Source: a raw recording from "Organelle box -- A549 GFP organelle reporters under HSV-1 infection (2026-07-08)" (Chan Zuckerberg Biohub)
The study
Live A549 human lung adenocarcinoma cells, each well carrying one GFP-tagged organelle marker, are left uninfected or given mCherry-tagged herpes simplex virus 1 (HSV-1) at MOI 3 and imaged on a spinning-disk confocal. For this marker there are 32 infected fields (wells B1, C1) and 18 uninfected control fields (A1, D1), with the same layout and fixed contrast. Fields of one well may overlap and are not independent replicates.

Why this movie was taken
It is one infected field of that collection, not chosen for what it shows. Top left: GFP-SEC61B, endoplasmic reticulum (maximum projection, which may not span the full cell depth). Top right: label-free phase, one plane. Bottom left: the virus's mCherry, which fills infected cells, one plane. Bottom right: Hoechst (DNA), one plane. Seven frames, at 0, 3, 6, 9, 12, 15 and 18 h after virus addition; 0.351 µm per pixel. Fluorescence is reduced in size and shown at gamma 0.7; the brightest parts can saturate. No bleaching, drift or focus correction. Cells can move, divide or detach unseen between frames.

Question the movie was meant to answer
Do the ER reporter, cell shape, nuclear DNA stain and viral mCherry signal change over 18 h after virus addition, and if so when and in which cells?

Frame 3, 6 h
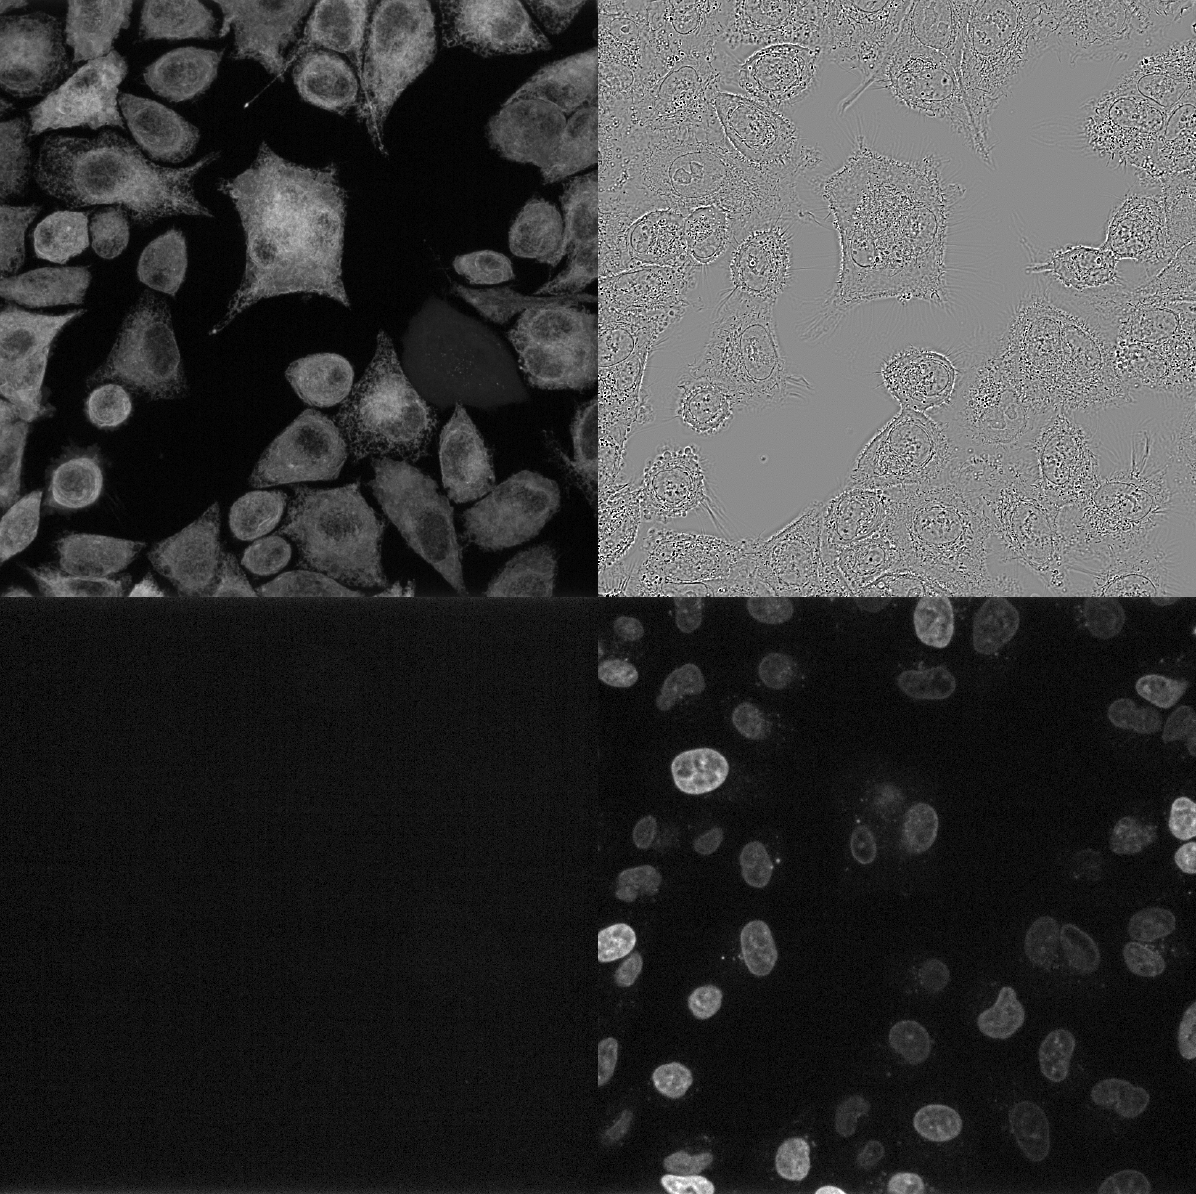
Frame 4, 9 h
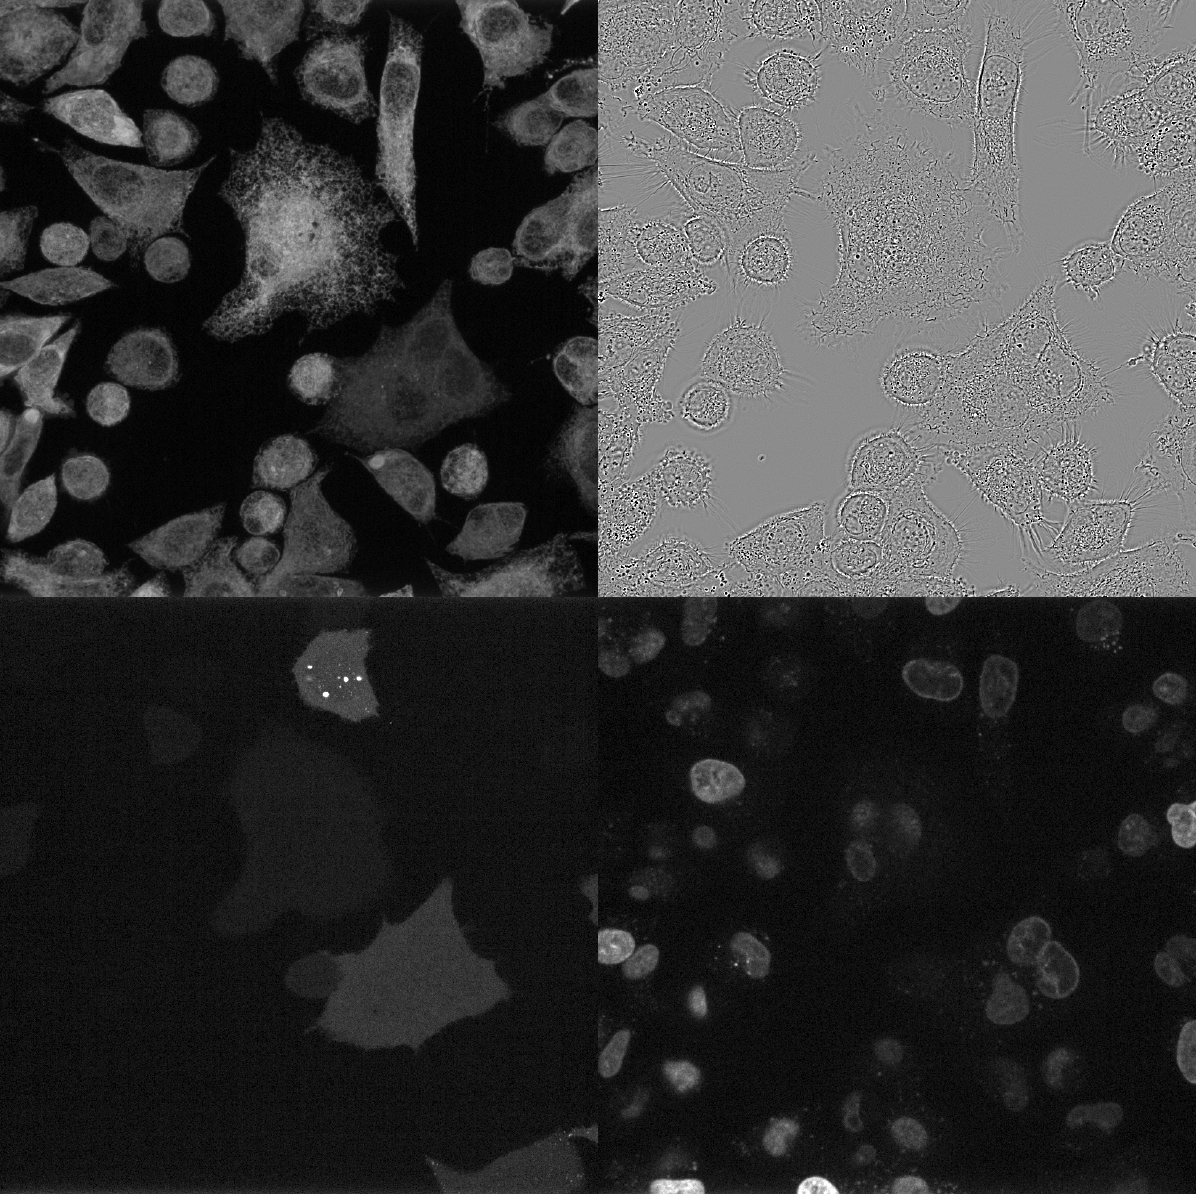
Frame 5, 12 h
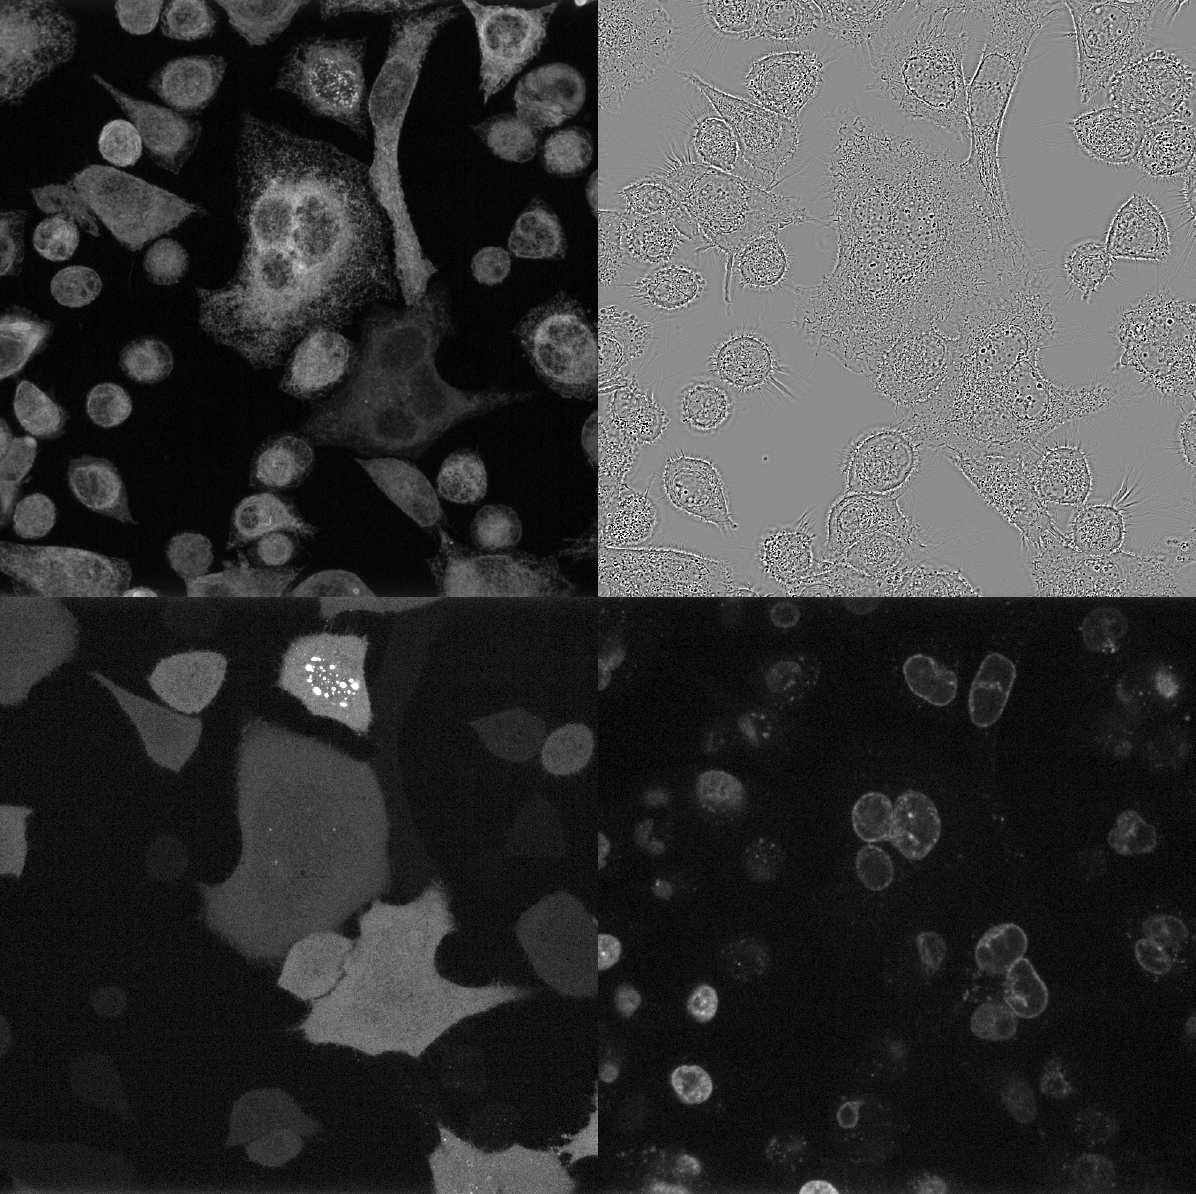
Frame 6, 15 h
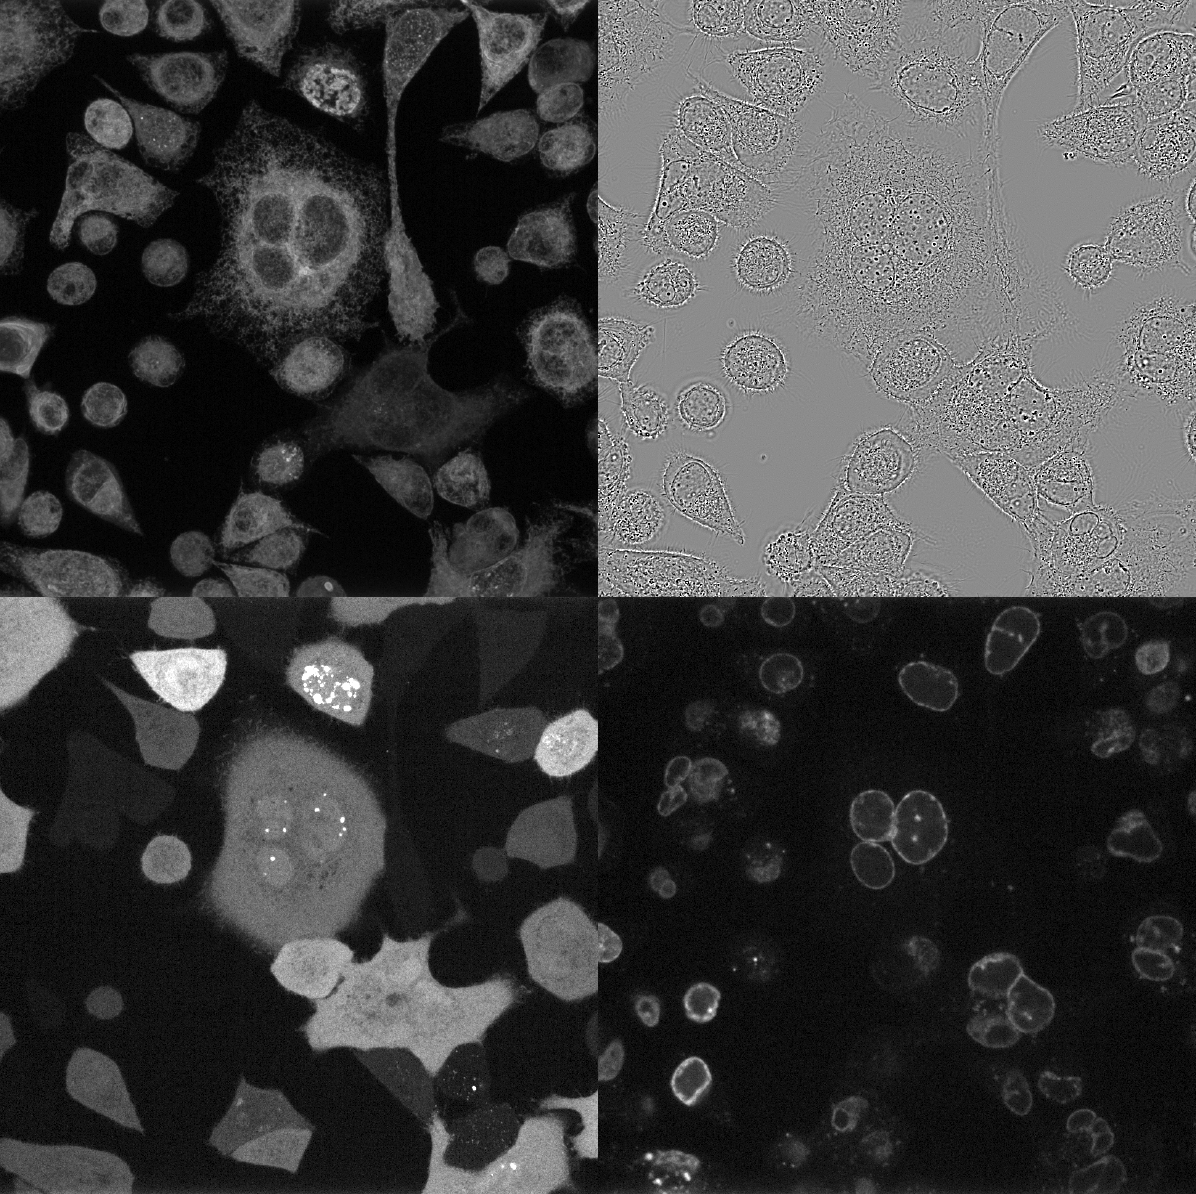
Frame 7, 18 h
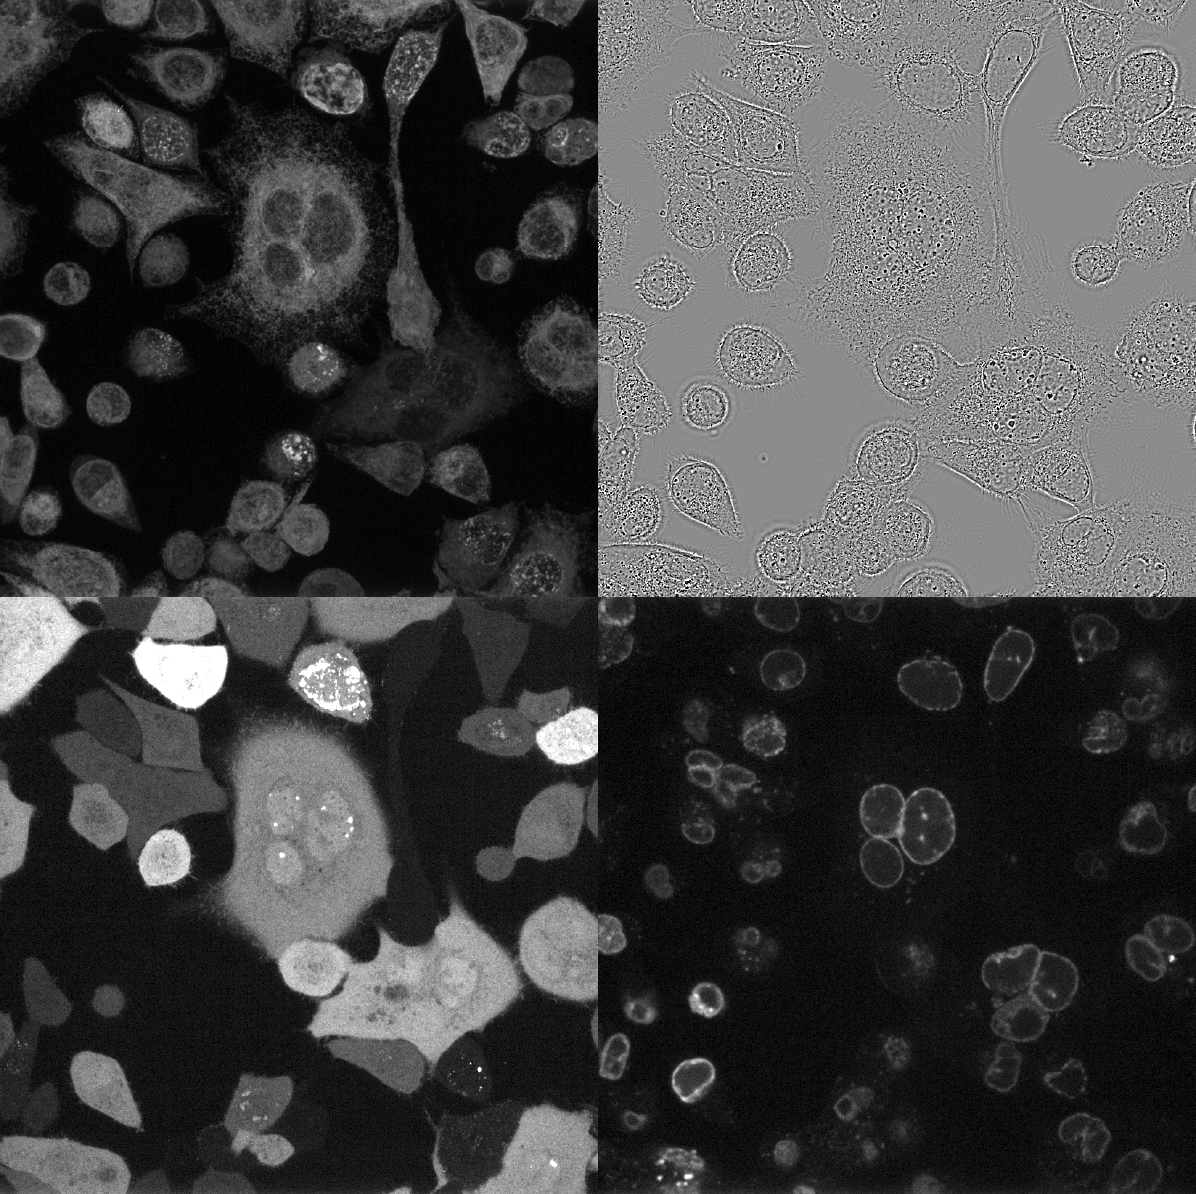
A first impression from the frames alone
A faintly mCherry-positive cell apparently fuses with a reporter-negative neighbour, and their three nuclei later gather and share a rimmed state. Seen: at 6 h two cells differ sharply in SEC61B. At 9 h one broad cell holds three nuclei, with intermediate SEC61B and even mCherry. By 12-18 h its nuclei lie tightly together and have pale interiors with Hoechst rims. Known: HSV-1 surface glycoproteins can drive cell fusion. Inference: fusion may have carried virus or viral proteins into a cell at an earlier stage, so the added nucleus converted after merging. The 3 h gap hides the event, and the partner may already have been infected.

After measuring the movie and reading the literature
Herpes-infected cell merges with neighbour; nuclei convert in turn
In one pair of cells in a herpes-infected culture, an infected two-nucleus cell lacking the green marker appears to merge with a green neighbour between 6 and 9 hours, and the neighbour's nucleus shows infection changes several hours later than the other two.

One clear fusion is seen in the main movie and one probable in 3 other infected fields; none was recognised in 2 controls. That the virus caused it, and that fusion carried the infection across, are untested.

HSV-1 places fusion proteins on the surface of infected cells, so such a cell can in principle merge with a neighbour. Here chance supplied a label: one binucleate A549 cell lacks the GFP-SEC61B reporter and the mononucleate cell touching it is bright.

At 6 h they are distinct (GFP 43 against 160), and only the reporter-poor cell has a trace of viral mCherry (18.9 grey; neighbour 16.75; ground 16.57). At 9 h a single outline holds three nuclei, its area near the parents' sum, with both colours equal across it (GFP 69 and 65; mCherry 52.7 and 52.2). GFP, an ER membrane protein, now outlines nuclei that had none, as joined ER would give. Overlap in a maximum projection would show the brighter value, not an intermediate one. Total GFP is 22% below the parents' sum and keeps falling, so conservation is only rough. Three of three infected reporter-poor cells in field_B_1_12 kept low GFP to 18 h, against the idea that infection raises it.

In field_B_1_12, another well, two bordered cells become one L-shaped cell between 9 and 12 h with equal mCherry (66.4, 65.8 grey), but GFP readings are less equal (56.8, 46.0) and the partners were similar beforehand: probable only. Multinucleate cells pre-exist in controls, so spontaneous fusion stays possible.

The first reader said the three nuclei share a rimmed state from 12 h. They do not. At 12 h pale interior covers 58 and 51% of the two older nuclei but 10% of the added one, which shows one small void that grows at 15 and 18 h. The lag is about 6 h in this one cell. It fits virus delivered at fusion, a slower independent infection at MOI 3, or ordinary variation: the older pair already differed at 6 h (3 and 22%), and the probable second fusion shows no more than about 3 h. I did not measure never-fused multinucleate cells, and Hoechst is a single plane.

The record has no paper and does not discuss fusion. HSV-1 fusion, gathered nuclei and passage of virus to uninfected cells are known, and content mixing was filmed for the related VZV (PMC4431828). What is left is live staging of separate nuclei in one HSV-1 fused cell, n = 1: a lead, not a result. Faster imaging of mixed reporters, a gB or gD block and ICP4/ICP8 staining would decide it.

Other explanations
1. Two overlapping cells (about 3%). A maximum projection of a bright cell over a dim one keeps the bright value (160), not 67; single-plane mCherry is equal in both halves.
2. Donor left, poor cell raised its own SEC61B (about 4%). Against: nuclei go 2 to 3 with the third at the donor's site; 3 of 3 infected poor cells elsewhere gain no GFP. For: the 3 h gap hides the event, and total GFP is not exactly conserved.
3. Re-fusion of sister cells (about 1%): different reporter level since 0 h, no mitosis seen.
4. Spontaneous, non-viral fusion (about 20-25% of the cause): multinucleate cells exist at 0 h and in controls; only 2 controls checked.
5. For the lag: independent slow infection of the donor (about 45%), delivery at fusion (about 35%), ordinary nucleus-to-nucleus variation or one-plane sampling (about 20%; the older pair already differed at 6 h).

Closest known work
Nearest opened: PMC4431828: VZV-infected non-neuronal cells fuse with neurons; host and viral fluorescent proteins mix, with time-lapse; similar protein transfer to axons with HSV-1. Same: alphaherpesvirus fusion shown by content mixing. Differs: VZV and neurons, no ER reporter; passages read give no per-nucleus staging.
PMC10675736 (opened): HSV-1 isolates HB94 and HN19 in Vero; nuclei 'closely gathered' in syncytia, and a small portion of membrane fusion even in the weaker strain. Differs: fixed, 24 h, MOI 0.01.
PMC8472851 (opened; review): surface glycoproteins drive cell fusion and pass virus into uninfected cells.
PMC10892784 (opened): gB, gD, gH/gL sufficient for fusion; syncytial strain ANG.
PMC13556964 (opened; review): syncytium-forming HSV-1.
PMC6546242 (opened; review): each genome can start its own replication compartment.
PMC7948757 (opened): staged HSV-1 reporter imaging; passages read do not mention syncytia.
PMC5378911 (search result only): chromatin margination, the rimmed state.
Left as possibly new: only the live staging of separate nuclei in one HSV-1 fused cell, n = 1.

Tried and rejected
Could processing create it? Not the merge: GFP is a maximum projection, which cannot turn 160 over 43 into 67, and mCherry is a single plane. No temporal averaging. Gamma was undone; size reduction cannot equalise two cells. Integrated GFP from a maximum projection is only approximate. Hoechst is one plane, so void fraction could depend on depth; the three nuclei are sharp together at 12 h, which lowers but does not remove this. The 3 h interval hides the event.
Automatic nuclear watershed failed at 15-18 h; ellipses of a check were offset; a check is used only where it fits.
Reporter-poor cell finder detects the main cell at 0-6 h and loses it at 9 h, and follows the field_B_1_12 cells to 18 h; at 12-18 h it also fires inside the fused cell, where GFP has dimmed to 27-31 grey. The poor cell at the corner of field_B_1_12 was not mCherry-positive at 9 h (16.7) and is not counted.
Second event points: at 12 h mCherry 66.4 and 65.8 grey, but GFP 56.8 and 46.0, and at 9 h mCherry 22.6 and 25.4, so the partners were not sharply different before; at 15-18 h one fixed point gives lower values (mCherry 64 vs 110, 56 vs 118) and probably lies off the cell. Hence 'probable' only.
field_C_1_14 and field_B_1_15: touching infected cells, none clearly merging.

